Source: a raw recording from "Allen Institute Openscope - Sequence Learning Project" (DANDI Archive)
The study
Head-fixed mice on a running wheel passively watch three 2 s greyscale natural movie clips (A, B, C) while two-photon microscopy images four visual cortical areas at two depths each. Random-order sessions precede and follow training sessions (50 min of repeated A-B-C, then 20 min of random order). The study asks whether cortical neurons come to predict a learned sequence, and whether this is common to several areas.

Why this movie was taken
It is one of many recordings, not chosen for its content, from the random-order part after 500 A-B-C repeats (one earlier training session on record), 57 min into the session. Awake female mouse 677038, 103 days, Cux2-CreERT2;Camk2a-tTA;Ai93; V1, 265 µm deep. GCaMP6f in upper-layer excitatory neurons brightens when a cell fires. Left: fluorescence; right: dF/F against each pixel's clip median, 0 to +40%. Speckle is noise. 1.19 µm/pixel; 142 frames, about 0.42 s apart, 0-59.26 s, each averaging 4 raw frames; motion-corrected, smoothed. Running speed 0 throughout. Onsets (s), 2 s apart from -1.2: B (-1.2), C (0.8), grey, grey, A, A, C (10.8), B, C, B, grey, A (20.8), C, A, grey, B, C (30.8), B, B, C, A, B (40.8), C, B, A, A, C (50.8), B, grey, A, A (58.8).

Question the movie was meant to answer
Which cells change in fluorescence, when, and is there any relation to the clip or grey screen shown?

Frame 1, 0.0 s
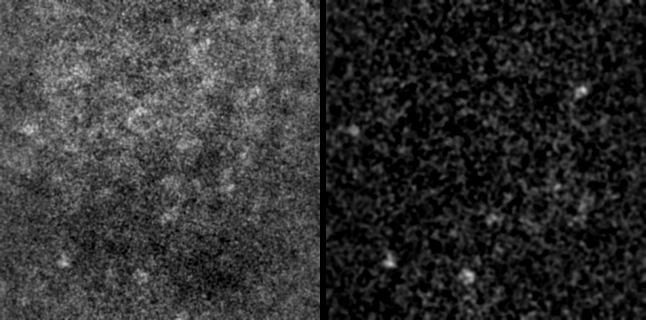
These are excitatory neurons of the upper cortical layers in primary visual cortex, probably deep layer 2/3 near the border with layer 4, in an awake mouse sitting still. They receive visual drive relayed from the thalamus through layer 4, along with local recurrent, inhibitory and feedback input. When one spikes, calcium enters through voltage-gated channels and binds GCaMP6f. The brightening rises quickly and fades over roughly a second, so it trails and smears the firing. In other work, such neurons fire sparsely, each preferring particular features and positions, so one natural movie clip should engage only a small subset. The mouse has just had 500 A-B-C repeats, and the random order now tests whether responses follow the clip itself, what preceded it, or neither.

Clip B has been on for 1.2 s, and the population is mostly quiet. About four compact, soma-sized spots stand above their own baselines, two of them fairly close together and the others widely scattered, with a fainter candidate or two; most of the field shows only noise. The raw fluorescence is dim, with a few cell bodies visible against diffuse signal, probably neuropil. These cells were probably firing within the last second or so, but a single frame cannot tell a response to B from spontaneous activity.

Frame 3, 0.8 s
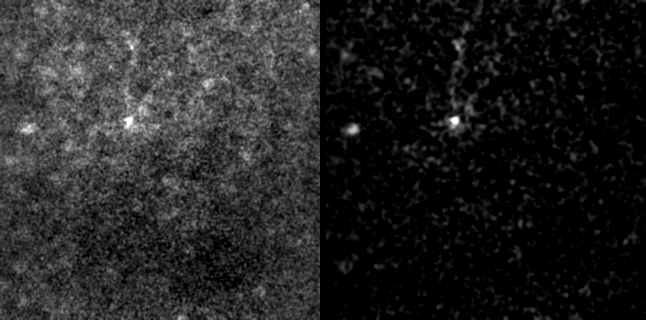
A new small set of neurons fires late in clip B, while most of those active at 0.0 s fall quiet. By 0.4 s, the neuron near the left edge has strengthened, and a strong transient appears in a previously quiet upper-central cell, with weaker ones to its right and near the lower right. By 0.8 s most have faded; the left-edge cell remains, dimmer.

The bright spot at 0.8 s is a neighbouring structure, about 23 µm from that upper-central cell. Thin processes rise from it, probably dendrites loaded with calcium by back-propagating spikes or strong synaptic input. The first cell has lost most of its signal within 0.4 s, as GCaMP6f can after a brief burst, and the tissue pattern stays in register with no sign of a focus change, so these are probably two neurons firing one after the other.

Clip C begins only at about 0.8 s, too late to drive the signals at 0.4 s. They may follow late features of B, spontaneous firing or anticipation; repeats of B must decide. The branched structure appears just as C begins, and each frame averages about 0.4 s, so its start cannot be assigned to either clip.

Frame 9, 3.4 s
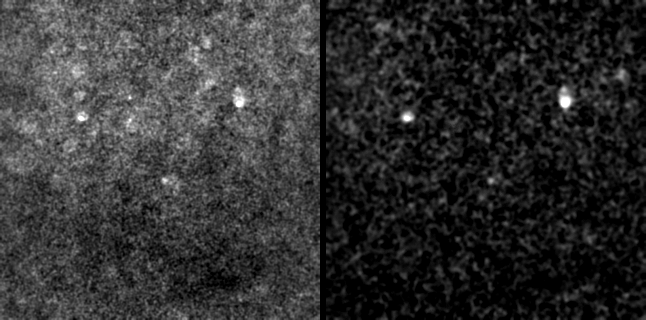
The population passes activity from one small set of neurons to another as clip C gives way to grey. The upper-central structure with the processes peaks about 0.5 s into C and then fades through 2.5 s, a believable GCaMP6f decay. Its long process has already lost about half its signal by 1.3 s, while the soma is still at its peak, perhaps because thin dendrites clear calcium faster than a soma.

Late in C, at 2.1 s, one neuron near the upper-left corner and another right of centre light up together. The second is almost gone 0.4 s later and the first is weaker, suggesting only brief firing. The field is nearly silent as grey begins. By 3.4 s, two different, widely separated neurons are bright, with a weaker one between and below them. Their firing began roughly within 0.6 s of C's offset, so they could be off-responsive, but spontaneous firing or a response to an omitted stimulus is equally possible from one transition.

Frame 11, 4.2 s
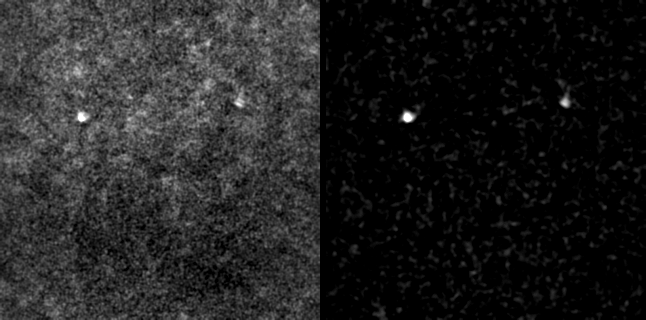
Two neurons keep firing into the grey screen while nearly all their neighbours stay quiet. Both cells, already bright at 3.4 s, brighten further and fill out to round somata at 3.8 s, about 1 s after C ended. GCaMP6f rises within a few hundred milliseconds of a spike, so this growth implies further spikes, probably short bursts. A brief off response locked to C's offset therefore fits less well; delayed or sustained off firing, spontaneous bursting or a response to the missing clip remain possible. Their shared timing may reflect common input, but two cells on one trial cannot show it.

By 4.2 s the left neuron is still bright and the right one much weaker, as if its firing stopped sooner. Background light drops across the field at the same moment, but the right cell still loses about 40% of its signal once that drop is removed, against about 20% in the left, so the difference is real. A thin process remains visible above the right soma. Weak patches on the left at 3.8 s stand out for one frame only, so they may be brief weak firing but cannot be followed.

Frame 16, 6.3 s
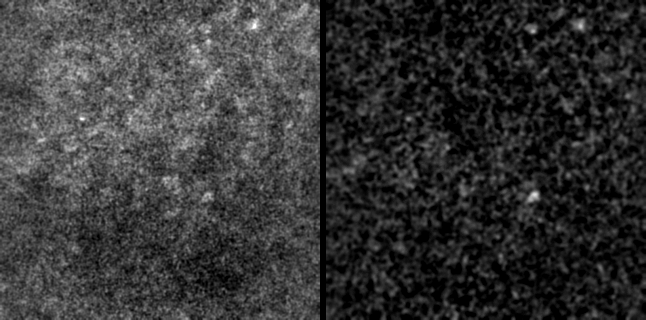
The two neurons that fired early in the grey period fall silent, and by 5.5 s the population is almost quiet. The left cell dims in steps from 4.2 to 5.0 s and is lost by 5.5 s, while the weaker right one is gone by 5.0 s. This gradual fade fits GCaMP6f releasing calcium as the cell clears it after spiking stops. Neither fires again when the second grey slot begins at 4.8 s, so they do not simply track each missing clip; delayed off firing or spontaneous bursts remain possible. A faint lower-left cell signals at 4.6–5.5 s, away from the patches seen at 3.8 s.

A new upper-right neuron then fires at 5.9 s and is already fading at 6.3 s, when a cell below and right of centre and a weak one near the top light up. Clip A starts only at 6.8 s, so these are probably spontaneous, though anticipation cannot be excluded.

Diffuse signal also rises across the field at 6.3 s, by about 4%. It grows somewhat more in bright tissue than in dim, and the tissue pattern does not change, so brief neuropil activity fits better than a focus shift; a change in background light could contribute.

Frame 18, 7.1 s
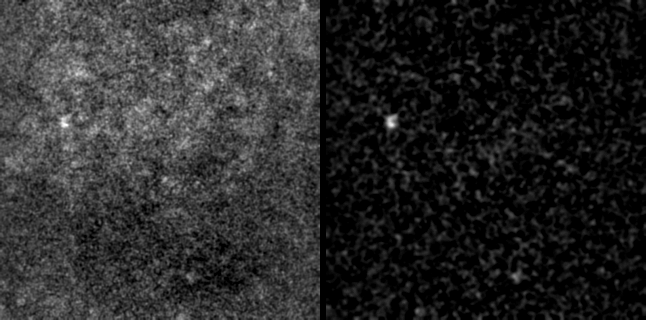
V1 is nearly silent as the grey screen ends, and then one neuron fires strongly just as clip A begins. The cell below and right of centre, bright at 6.3 s, has lost most of its signal by 6.7 s, and the two near the top have dimmed, so each probably fired only briefly. In this mouse line, isolated single and paired spikes are mostly missed in wide fields (PMC8060029), so even a small signal probably means several spikes, and silence here means little bursting rather than no spikes. At 7.1 s, about 0.3 s into A, a soma-sized structure on the left side is clearly bright, with a weaker cell far away at lower right. The left one lies beside the small point seen at 6.3–6.7 s, so it is not simply that point growing brighter.

V1 responds within about 0.1 s in other work and GCaMP6f rises quickly, so this fits an onset response to A. Spontaneous firing is equally possible until A repeats at 8.8 s.

The diffuse rise at 6.3 s had already fallen by half before A appeared, so it was not driven by the clip.

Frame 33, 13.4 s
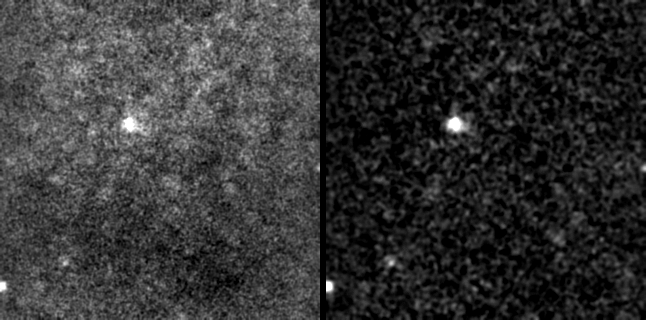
One neuron above centre becomes the most active cell in view, firing strongly through clip C while the population stays sparse. It already shows at 9.7–10.1 s, about 1 s into the second A, so C cannot have started it. By 11.3 s, 0.5 s into C, its soma is much brighter and thin processes light up, probably dendrites filled with calcium by back-propagating spikes. The soma is fuller still at 12.6 s, implying continued firing, with the main process still visible; by 13.0–13.4 s, in early B, the process is lost although the soma stays bright. Thin dendrites probably clear calcium faster than the soma, or firing has become less bursty.

It occupies the same place as the branched structure active in the first C and has the same processes, so it is almost certainly the same neuron, a hint of a C-related response. This bout began before C, however, so anticipation or spontaneous bursting remains possible.

The left neuron that fired at the first A's onset does not repeat in the second, weakening the onset-response reading, though adaptation could explain it. An upper-right-edge neuron instead fires near the end of both As, at 8.8 s and 10.5–10.9 s. The lower-left-edge neuron switches on at 12.2 s, late in C, and stays strongly active into B.

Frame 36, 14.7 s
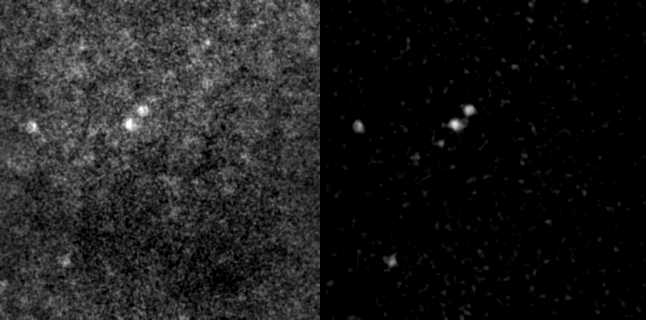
Late in clip B, V1 recruits a small new group of neurons beside the one already firing. By 14.3 s, 1.5 s into B, a cell touching the persistent neuron's upper right becomes strongly active after only a hint at 13.9 s, so it probably fired a short burst. A weaker spot appears on the opposite side, and the lower-left neuron peaks at the same time. A left-edge neuron, faint at 14.3 s, is clear by 14.7 s, while the lower-left-edge neuron that began in C fades out.

The upper-right partner and the lower-left neuron lie exactly where cells were active in the first B, at 0.4 and 0.0 s, and that B also ended with activity at the left edge. They may follow late features of B; anticipation of the next clip is also possible, and two trials cannot exclude chance.

The persistent neuron has now stayed active through A, C and B, which weakens the C-related reading. Background light is raised in mid-B and drops by 14.7 s, about equally in dim and bright tissue, so this is not focus. The lower-left neuron's decline remains once that drop is removed, and the left-edge neuron brightens despite it.

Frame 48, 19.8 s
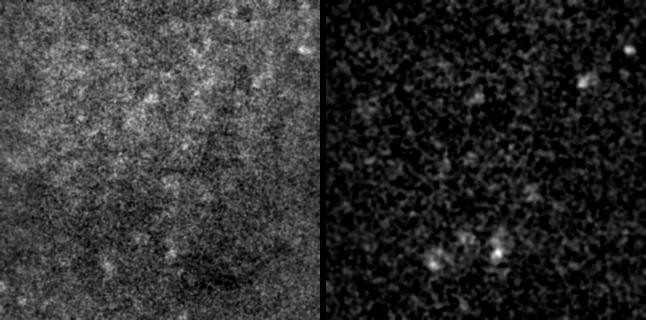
V1 repeats part of its earlier late-B activity, the best hint so far of clip-locked firing. The neuron above centre fades through C and is lost by 17.2 s, early in B, as calcium clears after its long bout of firing. No new strong response marks this third C, which further weakens the C-related reading.

The lower-left-edge neuron is silent through most of C, with at most a flicker at 16.4 s, and turns on abruptly at 17.7 s, 0.9 s into B. It was already firing late in C before the previous B, so its start is not fixed, but both bouts run through B. By 18.1 s, 1.3 s into B, the lower-left neuron fires again at nearly the delay it showed in the previous B, and the left-edge neuron follows weakly at 18.5 s. At 18.9 s, just after B ends, a cell above centre is bright; it sits about 8 µm to one side of the persistent neuron's upper-right partner, so it is probably a close neighbour. Another lights up near the lower-left corner. Both of these B trials followed C, so clip content and order cannot be separated.

By 19.8 s, in grey, activity has moved to two lower and two upper-right spots. The lower ones look blurred, so they probably lie slightly above or below the plane. The diffuse rise is about equal in dim and bright tissue and the tissue pattern is unchanged, so it is background light rather than a focus change.

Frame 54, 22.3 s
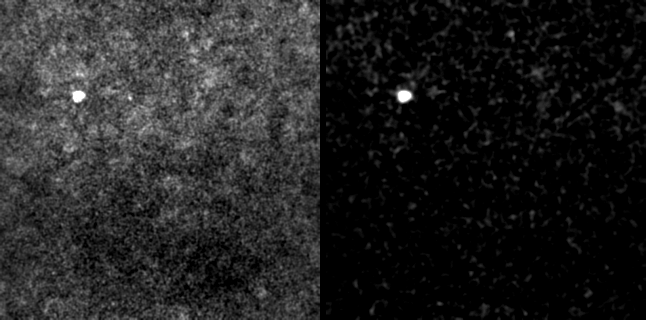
V1 falls almost silent before clip A begins, and then a single neuron-sized structure brightens abruptly about 1.5 s into it. The two lower and two upper-right spots weaken by 20.2 s, and a faint cell on the upper left appears. By 20.6 s nearly all are gone, still in grey. They lose roughly a third to a half of their signal between 19.8 and 20.2 s, an ordinary GCaMP6f decline after firing stops, and the tissue pattern stays in register, so no focus change is needed.

No cell stands out from 20.6 to 21.9 s, so the left neuron seen at the first A's onset does not repeat. This further weakens the onset-response reading.

At 22.3 s the new upper-left structure goes from undetectable to a fluorescence rise of about 44%, close to the strongest cells so far. A high-frequency burst could do this within 0.4 s, and its compact shape fits a soma. But its uniform, sharp-edged signal in one frame could also come from a transient bright particle or detector event. A gradual decay would favour a neuron, and a return in later A clips would favour a clip response.

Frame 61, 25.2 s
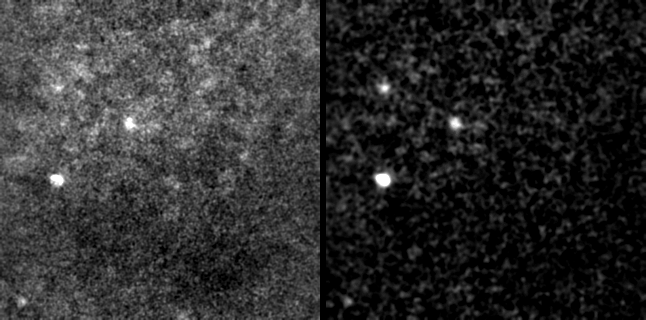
V1 hands activity from the upper-left structure of late A to a dendrite-bearing neuron during clip C. The upper-left signal declines over about 1-2 s, which favours a GCaMP6f transient in a real neuron over the particle or detector event I considered. A neuron above and left of centre is at most faint at 23.1 s, then strong by 23.5 s, 0.7 s into C. Two processes rise from its soma, probably dendrites invaded by back-propagating spikes; they fade by 24.8 s while the soma persists, dimming by 25.2 s.

It lies in the same place as the earlier branched cell, so its rise after C's onset revives the C-related reading. However, it gave no clear new response to the third C, so context or spontaneous bursting remains possible. The upper-right-edge neuron is active at 22.7–23.1 s, again around the end of A.

At 25.2 s, 0.4 s into the next A, a left-side neuron fires strongly, and a weaker cell appears above it. This could be an A-onset response, but the neuron lies almost 70 µm from the one active at 7.1 s, and it was silent in the earlier As, so no A-onset neuron has repeated.

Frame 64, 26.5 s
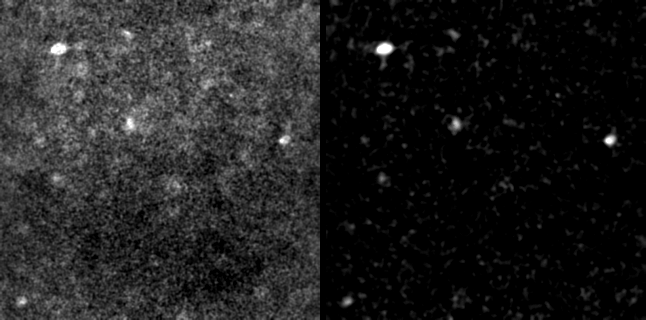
V1 adds two strongly firing neurons late in clip A, at the upper left and at the right edge. The upper-left neuron is faint at 26.1 s and very bright by 26.5 s, 1.7 s into A, with short processes that are probably calcium-loaded dendrites. The previous A ended with a similarly abrupt upper-left signal, but that came from a different neuron about 60 µm away, so neither cell has yet repeated. The right-edge neuron is undetectable at 25.6 s, strong at 26.1 s and still strong at 26.5 s; it too was silent in the first three As. Late features of A, spontaneous firing or chance fit equally well until A returns.

The left neuron fades stepwise from 25.2 to 26.5 s, as expected if it fired a burst near A's onset and then stopped. The dendrite-bearing neuron from C stops dimming at 25.6–26.5 s, so it probably still fired during A. Two cells near the top peak at 26.1 s and weaken quickly. Another left-side cell appears only at 26.1 s, and a lower-left-corner neuron signals weakly through most of A.

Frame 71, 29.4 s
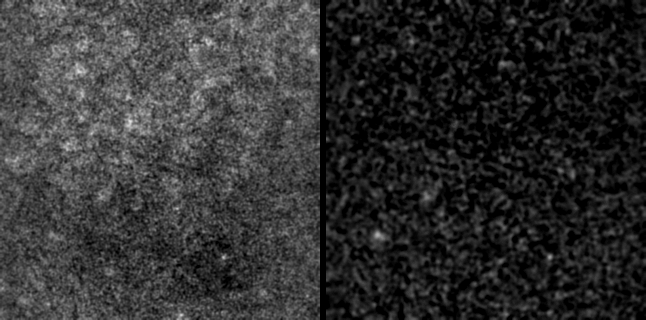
V1 keeps a sparse, shifting set of neurons firing through the grey screen, then falls nearly silent as clip B begins. The upper-left neuron from late A loses about half its signal by 26.9 s and is gone by 27.3 s; the right-edge cell drops even faster. The dendrite-bearing neuron holds on and fades more gradually. These unequal declines, with the tissue pattern unchanged, fit neurons that stopped spiking at different times rather than a focus change.

A lower-left-corner neuron, already active before A ends, peaks at 26.9 s, so grey did not start its firing. By 27.3 s, left-side and upper-right-edge neurons become active and stay bright at 27.7 s. The upper-right-edge cell also fired near the ends of earlier As, so a response to late A or its offset is possible, though spontaneous firing fits too.

Late in grey, at 28.6 s, a left-of-centre neuron, faint at 27.7 s, is strong, with another above it and one near the left edge. The one above lies where the left neuron of the first grey period fired at 3.4–5.0 s, so the same cell has probably now fired in two of four grey slots. They precede B and fade through its onset, so B did not cause them. By 29.4 s only a weak lower-left cell is new, giving no clear B-onset response.

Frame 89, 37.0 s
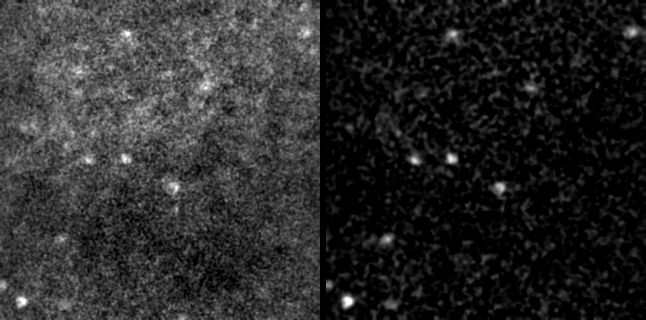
V1 again recruits neurons well into clip B rather than at its onset, strengthening the evidence for a delayed B-related response. The lower-left-edge neuron is strong at 29.8 s, 1.0 s into B, and dims by 30.7 s. It fires again from 33.6 s and 35.7 s, about 0.9 s into each of the next two Bs, and is weak by 37.0 s. It began late in C once earlier, so it probably favours B content, though not strictly.

Two adjoining left-edge cells also take part: one at 30.3 s, late in B, and its neighbour at 30.7 s, fading during C. The neighbour is silent at 33.2 s, 0.4 s into the next B, active again at 34.5 s, brightest at 35.3 s in the repeated B, and gone by 37.0 s. The branched cell's upper-right partner, active late in two earlier Bs, appears weakly at 34.5 and 36.6 s, 1.7–1.8 s into each, while the branched cell itself is quiet. The upper-left neuron that fired late in A at 22.3 s fires here in mid-B, at 33.6–34.5 s, so it is not specific to A.

During C, at 31.9 s, a process-bearing neuron left of centre and a central pair are active, but one of the pair already fired in B.

The wider group at 37.0 s is only 0.2 s into C. Its upper-right-edge and left-of-centre members were already signalling in B, so C did not start them; the bright lower-left-corner cell also fired just after earlier Bs. Late B drive, anticipation of C or spontaneous firing could explain the group.

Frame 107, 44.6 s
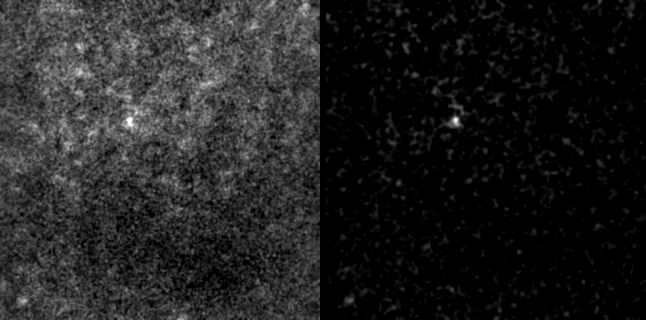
V1 repeats late-A firing in one neuron, then recruits another late-B group. The right-edge neuron fires strongly at 40.3 s, 1.5 s into A, as it did 1.3–1.7 s into the previous A, and it was quiet in between. An upper neuron fires with it. Three earlier As evoked nothing in the right-edge cell, so any A response is unreliable or recent, and the upper-left cell of 26.5 s stays silent.

At 42.4 s, 1.6 s into B, three upper-right neurons and one near the upper-left corner fire together; most have faded by 43.3 s. One of them also fired 1.5 s into the B after grey. The lower-left-edge neuron is active 1.2 s into B, at 42.0 s, supporting its B preference. From 42.9 s, as C begins, the lower-left-corner neuron fires with its weaker neighbour, as around the previous B-to-C transition. GCaMP6f lags, so late-B drive could explain this; anticipation or early C also fit. The same corner cell fired after the B that led to grey, at 18.9 s, so C seems unnecessary, but its firing near an A-to-grey change shows it is not strictly B-specific.

Within C, a lower-left neuron fires strongly at 38.2 s, about 24 µm from the one seen in B, and decays by 39.5 s; it is not evident in the next C. The branched cell is active 1.8 s into that C, but its absence at 38.2 s makes any C response unreliable.

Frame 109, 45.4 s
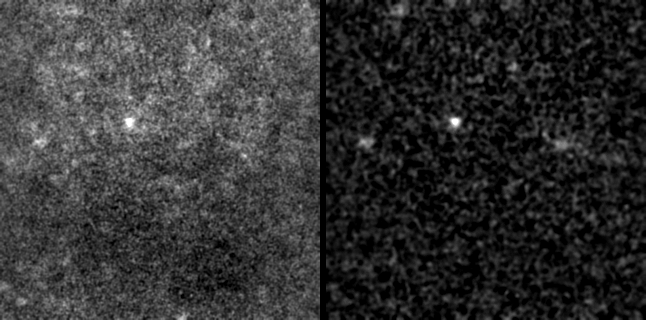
The branched neuron keeps firing as C gives way to B, so its activity is not confined to C. Its soma becomes brighter and fuller from 44.6 to 45.4 s, reaching 0.6 s into B; because GCaMP6f would by then be dimming from late-C spikes alone, further spikes probably continued into B. The process above it is weak and fades by 45.4 s, in line with its earlier bouts, in which dendritic calcium probably cleared before somatic calcium.

A left-side neuron appears at 45.0 s, only 0.2 s into B, and is still active at 45.4 s. An onset response is just possible, but late-C drive, anticipation or spontaneous firing could also explain it, and earlier B onsets recruited no clear group. The lower-left-corner neuron fades into the background.

At 45.4 s, a faint elongated structure right of centre joins a diffuse rise across the field. Every B in this recording has raised the background in its middle second by about 3%, equally in dim and bright tissue and without changing the tissue pattern. That points to light from the screen reaching the detector rather than neuropil activity or a focus change, so the rise itself is not evidence of firing; the elongated structure is too weak to call.

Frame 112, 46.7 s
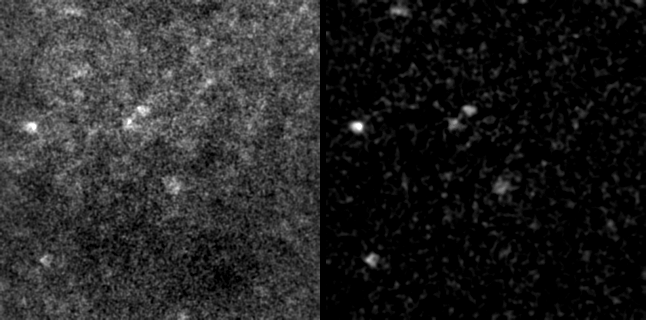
V1 again recruits a recognisable set of neurons late in clip B, the strongest support yet for delayed B-related firing. The left-edge neuron goes from faint at 46.2 s to the brightest cell at 46.7 s, 1.9 s into B, while the branched cell's upper-right neighbour strengthens. That neighbour has now fired in the last 0.5 s of five Bs and in no other clip, including three occasions when the branched cell was quiet, so light spilling from the branched cell does not explain it. A lower-left neuron also appears, but it is the one that fired in C at 38.2 s, about 24 µm from the cell active in the Bs at 12.8 and 16.8 s. For the left-edge neuron, its similar timing in the B after grey makes a preceding C unnecessary. Clip A has not begun, so it cannot drive this group; late B content fits best, though anticipation of the trained C remains possible.

The neuron near the upper-left corner fires from 45.4 s, peaking at 45.8 s; it also fired late in the previous B. The branched neuron peaks at 45.8 s, with a brief process below it, then dims. A broader central cell joins late. The right-of-centre structure becomes compact and bright at 45.8 s before fading, so it was probably a briefly firing cell. Background light falls at 46.7 s, so the new signals are not a general rise.

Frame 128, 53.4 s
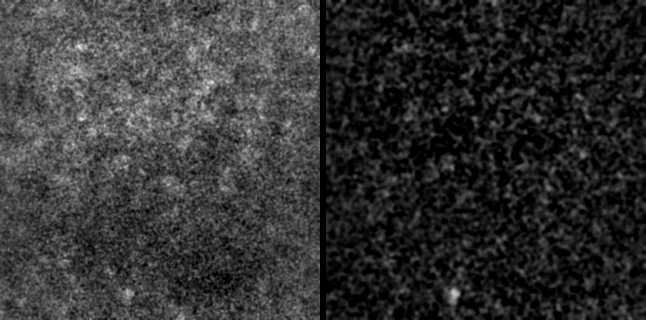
V1 fires the right-edge neuron late in clip A for a third and fourth time, the clearest A-related activity so far. At 48.3 s, 1.5 s into A, it gives its strongest response yet, and at 50.0 s, 1.2 s into the next A, a weaker one, so four successive As have recruited it 1.1–1.7 s after onset, whether C, B or A came before. It was silent in the first three As and flickers again 0.5 s into C at 51.3 s, so it is neither perfectly reliable nor strictly confined to A; a response acquired during the recording, or chance, remains possible.

The late-B group is gone by 47.9 s, 1.1 s into A. The left-edge neuron then fires at 49.2–50.0 s, 0.4–1.2 s into the second A, so late B drive cannot be carrying over and its B preference is weakened. The lower-left cell of 46.7 s is only faint at 50.0 s, and it is not the one that fired in the Bs at 12.8 and 16.8 s.

A neighbour just below the left-edge neuron fires strongly from 50.0 s to the start of C and then dims, as expected if spiking slows and calcium is cleared. At 52.1 s C adds a cell on the upper left that had earlier fired in grey, but not the branched neuron, so its C response stays unreliable. By 53.4 s, early in B, only a bottom cell is clear; the diffuse rise matches the background-light increase seen in each B.

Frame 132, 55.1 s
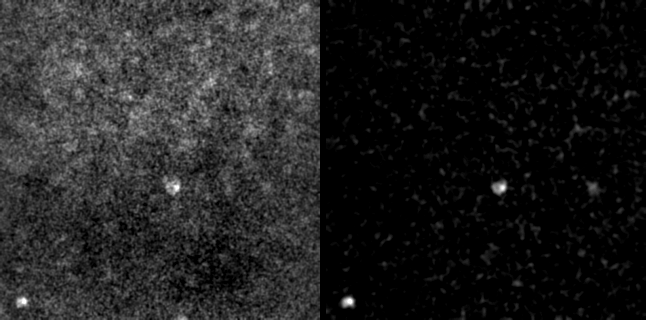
V1 goes quiet in mid-B, then recruits a few neurons around the change from B to grey. The bottom cell fades by 53.8 s, and no cell stands out at 54.2 s. By 54.6 s, 1.8 s into B, a central neuron fires strongly. Its ring-shaped signal fits GCaMP6f in cytoplasm around a nucleus, and a short process above it may be a dendrite. At 55.1 s, 0.3 s into grey, its soma is fuller and the process is lost.

The lower-left-corner neuron becomes very bright at 55.1 s, with a weaker cell to the right, although the surrounding field dims. If it is the cell seen at 18.9, 37.0 and 43.3 s, it again signals just after B, now before grey rather than C. That supports late-B drive, with GCaMP6f lagging, over a response to C; a response to B's offset or anticipation also fits. The left-edge neuron shows at most a faint, brief spot and the lower-left neuron stays silent, so the late-B group is not reliable.

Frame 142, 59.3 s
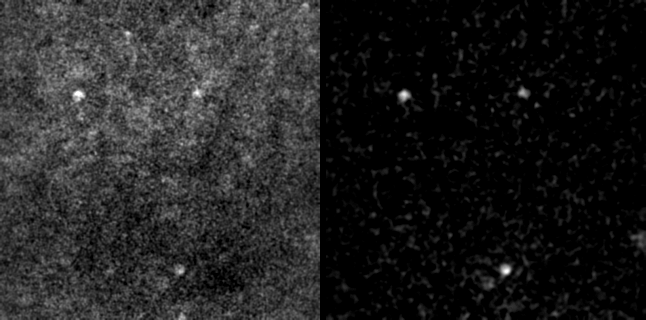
V1 quietens during grey, then one neuron fires at a similar delay in two successive A clips, a candidate A-onset response. The central and lower-left-corner neurons fade as grey continues, so their firing around the end of B was brief. A weaker neuron well to the right instead peaks about 1.1 s into grey, implying further spikes without a clip, and is almost gone by 56.3 s.

The repeating neuron, low and near the midline, is active at 57.2 s, 0.4 s into A, undetectable at 58.0 s, and bright again at 59.3 s, 0.5 s into the next A. Calcium left from the first bout cannot explain the second, but chance can, since it was not evident in any of the seven earlier As. The right-edge neuron that fired late in four successive As stays silent in the complete A here. A bottom-edge cell fires between the two bouts, later in the first A. Two upper neurons join at 59.3 s; the left one fired late in A at 22.3 s but also in B at 34.0 s.

Overall, firing stays sparse and variable from trial to trial. Even so, the sets of cells active late in a stimulus resemble each other more across repeats of the same stimulus than across different ones, so part of this activity follows what is shown. Sequence prediction cannot be separated from stimulus drive and spontaneous activity here.

